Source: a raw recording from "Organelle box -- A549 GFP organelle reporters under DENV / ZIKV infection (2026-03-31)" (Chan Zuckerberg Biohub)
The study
Live A549 human lung adenocarcinoma cells, each well carrying one GFP-tagged organelle marker, were imaged in 3D every 6 h on a spinning-disk confocal: two uninfected replicate wells, one Dengue-virus well and one Zika-virus well. The collection allows organelles and cell shape to be compared across these conditions over time.

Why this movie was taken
It is one of 9 TOMM20 fields from the Zika well (D2), not chosen for what it shows. Left panel: GFP-TOMM20 (mitochondrial outer membrane), a maximum projection that may not span the cells' whole depth, shown with gamma 0.7; the brightest parts can saturate. Right panel: label-free phase of the same field, one plane. Scale 0.352 µm per pixel. Four frames, at 0, 6, 12 and 18 h after the first; filming began a few hours after virus was added, dose not given. No channel reports which cells are infected. Cells can move, divide or detach unseen between frames. Bleaching, drift and focus are uncorrected. Fields of one well may overlap and are not independent replicates. Dengue (C2) and uninfected (A2, B2) fields share the layout and fixed contrast.

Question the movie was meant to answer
Do the mitochondrial network, cell shape or cell number change over 18 h in the Zika well, and if so how does this compare with the uninfected and Dengue wells?

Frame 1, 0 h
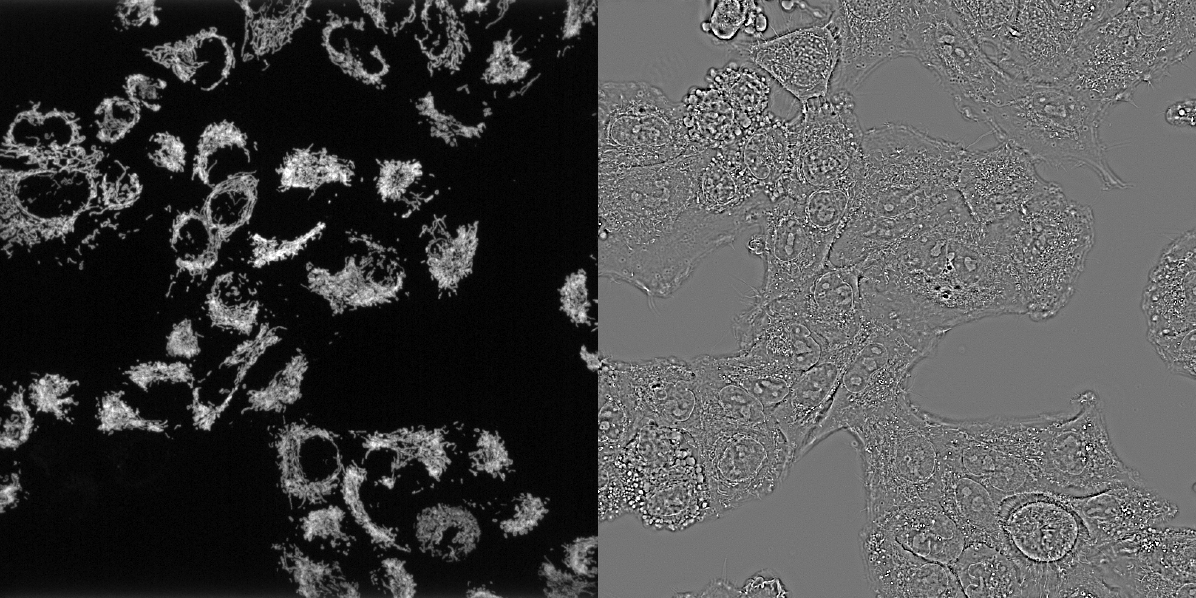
These are human lung adenocarcinoma cells growing as flat epithelial islands, and GFP-TOMM20, a receptor of the protein-import machinery, outlines their mitochondrial outer membranes. Mitochondria normally fuse, divide and travel along microtubules, so the network's form reflects the balance of those processes as well as cell shape. Zika virus replicates on remodelled ER membranes, which contact mitochondria. In other work, flaviviruses have been reported to elongate or fragment the network, depending on virus and cell type; in neural stem and glioblastoma cells Zika fragmented it after 24 h [PMC7785723]. This series asks whether any such change, or cell loss, emerges over 18 h.

A few hours after virus addition, most labelled cells keep dense tubular networks beside the nucleus. Some encircle it as long filaments, others gather in a one-sided cap, with short pieces at the periphery. Most cells are spread and in contact, with clear nuclei and nucleoli. One large rounded cell without a visible nuclear outline, its TOMM20 dimmer and finely punctate, is probably in mitosis. A few cells are heavily granular or vacuolated, possibly stressed, and a rounded, blebbing body at the upper edge may already be dying. Several cells at the lower left have almost no detectable marker, probably reflecting uneven expression. None of this identifies infection: this is a varied starting state, without widespread mitochondrial collapse.

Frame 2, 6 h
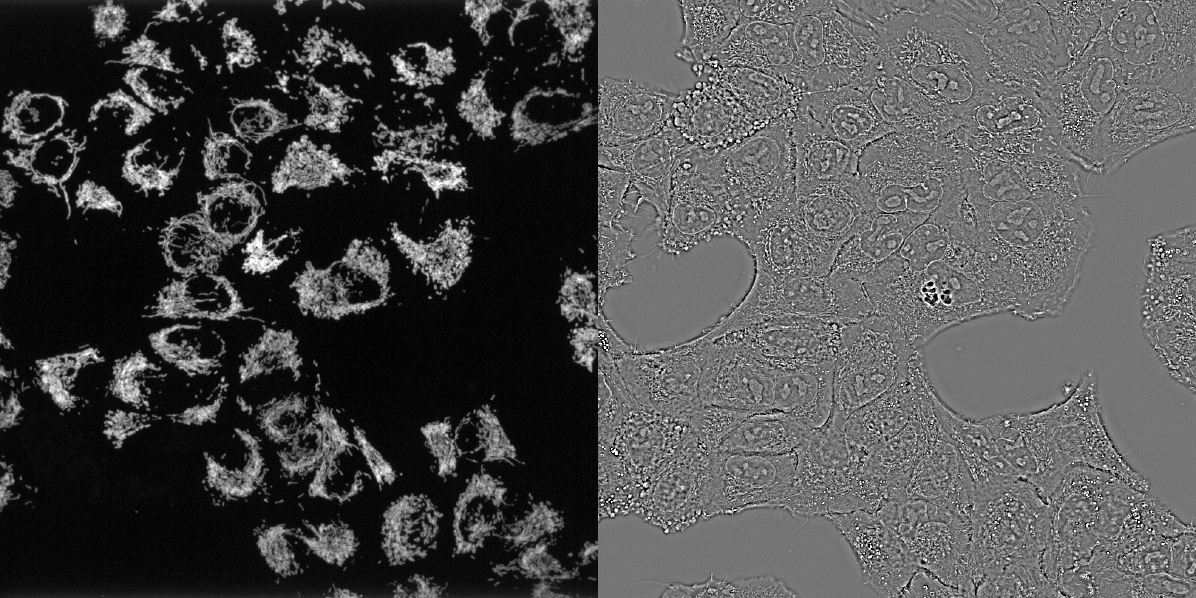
The island is still spreading and rearranging, with no sign of widespread cell loss: the sheet covers about 83% of the field, against 75% at the start. Cells now occupy the upper central gap, while the free edge at the left has become a smooth concave arc around the remaining space. Migration, spreading and division could all contribute; six-hour gaps prevent most cells from being followed.

The rounded cell has gone and flat interphase cells fill its place. This fits a completed division, though the daughters cannot be identified and detachment is not excluded. The blebbing body at the upper edge has also gone, and the granular cells near it have flattened and show clear nuclei, so their earlier rounding was not a commitment to die.

Mitochondria remain perinuclear, but their form varies between neighbours: several cells keep long filaments around the nucleus, while others hold dense masses of short, thick-looking rods. In the cell with dark vesicles, recognisable in both frames, the vesicles have enlarged into two conspicuous clusters pressed against a nucleus; its mitochondria stay densely packed and perhaps shorter, although crowding and focus make that uncertain. At the right free edge, a cell's tubules are also breaking up, about half of its resolvable pieces now being near-round. This mixture does not establish a Zika effect. The lower-left cells remain almost unlabelled yet intact in phase, supporting uneven expression.

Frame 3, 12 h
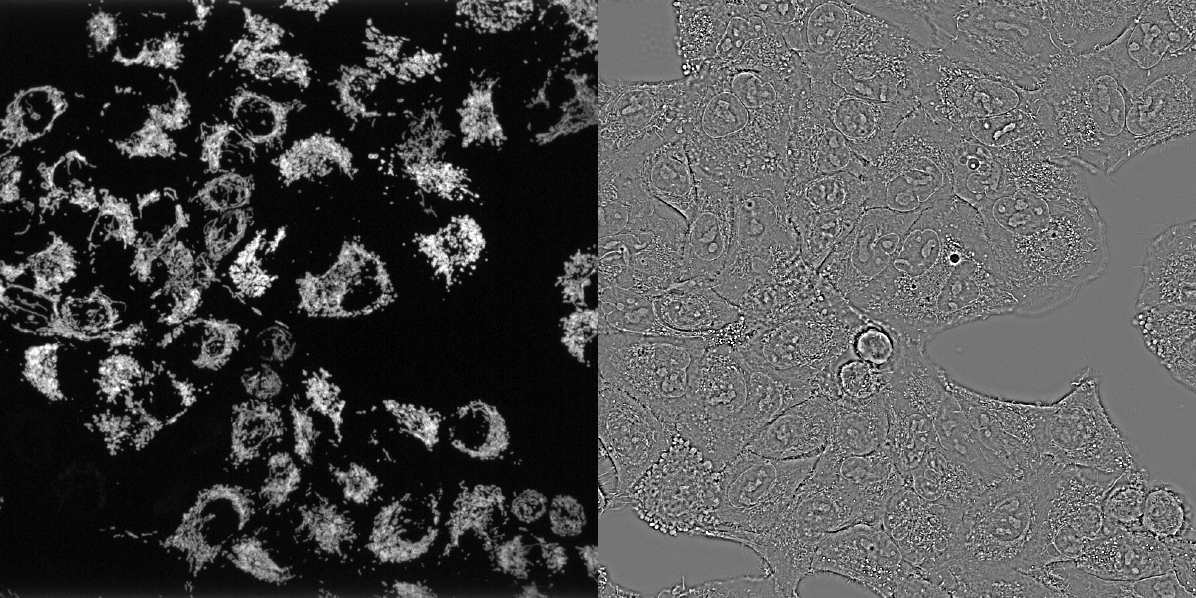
The epithelial sheet has closed the gap at its left side: cells with labelled mitochondria now occupy the space that the concave free edge enclosed at 6 h, and the sheet covers about 89% of the field. Crawling, spreading or contraction of that edge could each have done this. Near the former gap, some cells hold long, parallel filaments, perhaps drawn out with the cell body.

Proliferation probably continues too. Two pairs of small, rounded neighbours have appeared, one central and one at the lower right, each with sparse, dim TOMM20. Pairing and similar size suggest recently divided daughters, although division was not caught; dimness may partly reflect tall cells outside the imaged depth.

More cells now carry short, thick, beaded mitochondria, while neighbours keep filaments. The clearest case is the cell at the right free edge, where about four-fifths of the resolvable pieces are now near-round against half at 6 h; in the brightest central cell some already look hollow. This suggests a partial shift toward fission, less fusion or swelling. An occasional beaded cell is present in an uninfected field at this time, so infection, imaging stress and crowding all remain possible causes. The cell with dark vesicles retains just one obvious vesicle and remains attached. There is still no widespread cell loss.

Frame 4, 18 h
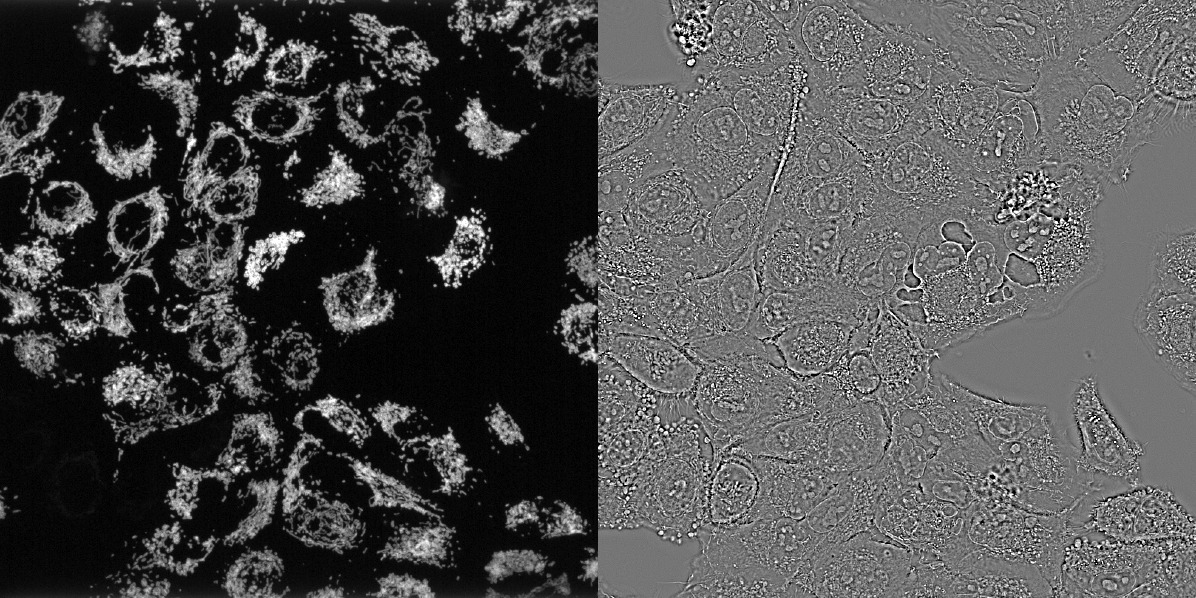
The epithelial sheet now shows its clearest signs of cell death so far, while most cells remain flat and attached. Two shrunken, coarsely granular bodies have appeared, one at the upper-left edge and one on the right-hand lobe. The first has only diffuse TOMM20, where a punctate mitochondrial mass lay at 12 h, and the second lies beside a compact bright clump, as expected if dying cells condense, probably by apoptosis. Similar bodies occur in uninfected and Dengue fields, so this death need not be viral. Beside the second, large clear-lumened compartments, the largest about 12 µm across, press against the nuclei; they could be vacuoles or gaps between separating cells. Nothing comparable stands out in the uninfected or Dengue fields examined, but smaller clear spaces surround two nuclei in another Zika field.

The central rounded pair has largely flattened, and sparse, short mitochondria now ring a nucleus there, supporting the view that these were recent daughters. The lower-right pair has begun to spread. Newly rounded cells at the upper-right margin and the lower left, one held by retraction fibres, are perhaps entering mitosis. A narrow cell now stands alone where the sheet's pointed corner was, probably left by retraction.

In the brightest central cell, TOMM20 outlines small hollow rings more clearly, suggesting swollen, rounded mitochondria, possibly from stress or high marker expression. Many neighbours keep long perinuclear filaments, so the network has not changed uniformly. Zika-induced damage is possible but not shown.

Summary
A549 cells form a migrating, proliferating epithelial sheet. TOMM20 outlines their mitochondria, whose form reflects fusion, fission, microtubule transport and cell shape. At 0 h most labelled cells held dense perinuclear networks, one rounded cell was probably in mitosis, and one blebbing body may have been dying. By 6 h flat cells had replaced the mitotic-looking cell, and the sheet had spread to leave a concave free edge at the left. By 12 h cells had filled that gap, and two rounded pairs, probably new daughters, had appeared; by 18 h the central pair had largely flattened and the other was spreading.

Short, beaded mitochondria became more conspicuous in some cells from 6 to 12 h, while neighbours kept long filaments through 18 h. At 18 h two coarsely granular bodies were the clearest signs of cell death, and clear compartments pressed on nuclei beside one. Most cells stayed attached, so growth and rearrangement outweighed loss.

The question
Partly answered. Cell arrangement clearly changed: the sheet grew from about 75% to 89% of the field, the left gap closed, and a narrow cell was left detached at a corner by 18 h. Cell number probably rose, as TOMM20-positive area went from 21% to 28% and daughter-like pairs appeared, but nuclei were not counted and migration contributes. Three uninfected fields and one Dengue field also filled in, and granular dying bodies appeared in uninfected and Dengue fields too, so growth and sporadic death are not specific to the Zika well.

Mitochondria changed strongly in individual cells and slightly on average: near-round pieces rose from 36% to 43% of resolvable pieces here and from 30% to 41% in a second Zika field, against 30 to 37%, 36 to 39% and 36 to 39% in the uninfected fields and an unchanged 32% in Dengue. The shift leans toward the Zika well but is small, overlaps control variation and comes from single wells. Infected cells are unmarked and filming began after virus addition, so none of it can be attributed to Zika.

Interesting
1. Clear-lumened compartments appear at 18 h where the cell with dark vesicles had been. A second Zika field shows smaller clear spaces around two nuclei; none stood out in the three uninfected fields or the Dengue field. Zika has been reported to cause ER-derived vacuolation in other cells [PMC6971992], but gaps between separating cells would look similar. The compartments are clear; their origin is a guess, and two fields of one well are few. ER and plasma-membrane markers, faster imaging and a viral-antigen stain would discriminate.

2. The brightest central cell shows hollow TOMM20 rings, clearest at 18 h, and the cell at the right free edge went from tubules to beads between 0 and 12 h (near-round pieces 9%, then 52%, then 83%, in small samples). Swelling, fission or marker overexpression could explain this, and an uninfected field also has a beaded cell. I am fairly sure of the shape change, but not of its cause. Membrane-potential dye, endogenous mitochondrial staining and antigen staining, plotted against GFP level, would test this.

3. Smooth concave edges span protruding corners; the left one closed, while the right one persisted until its corner cell separated. This suggests contractile actomyosin under tension, with moderate-to-low confidence. Labelled actin and myosin, laser cutting or myosin inhibition would test it.

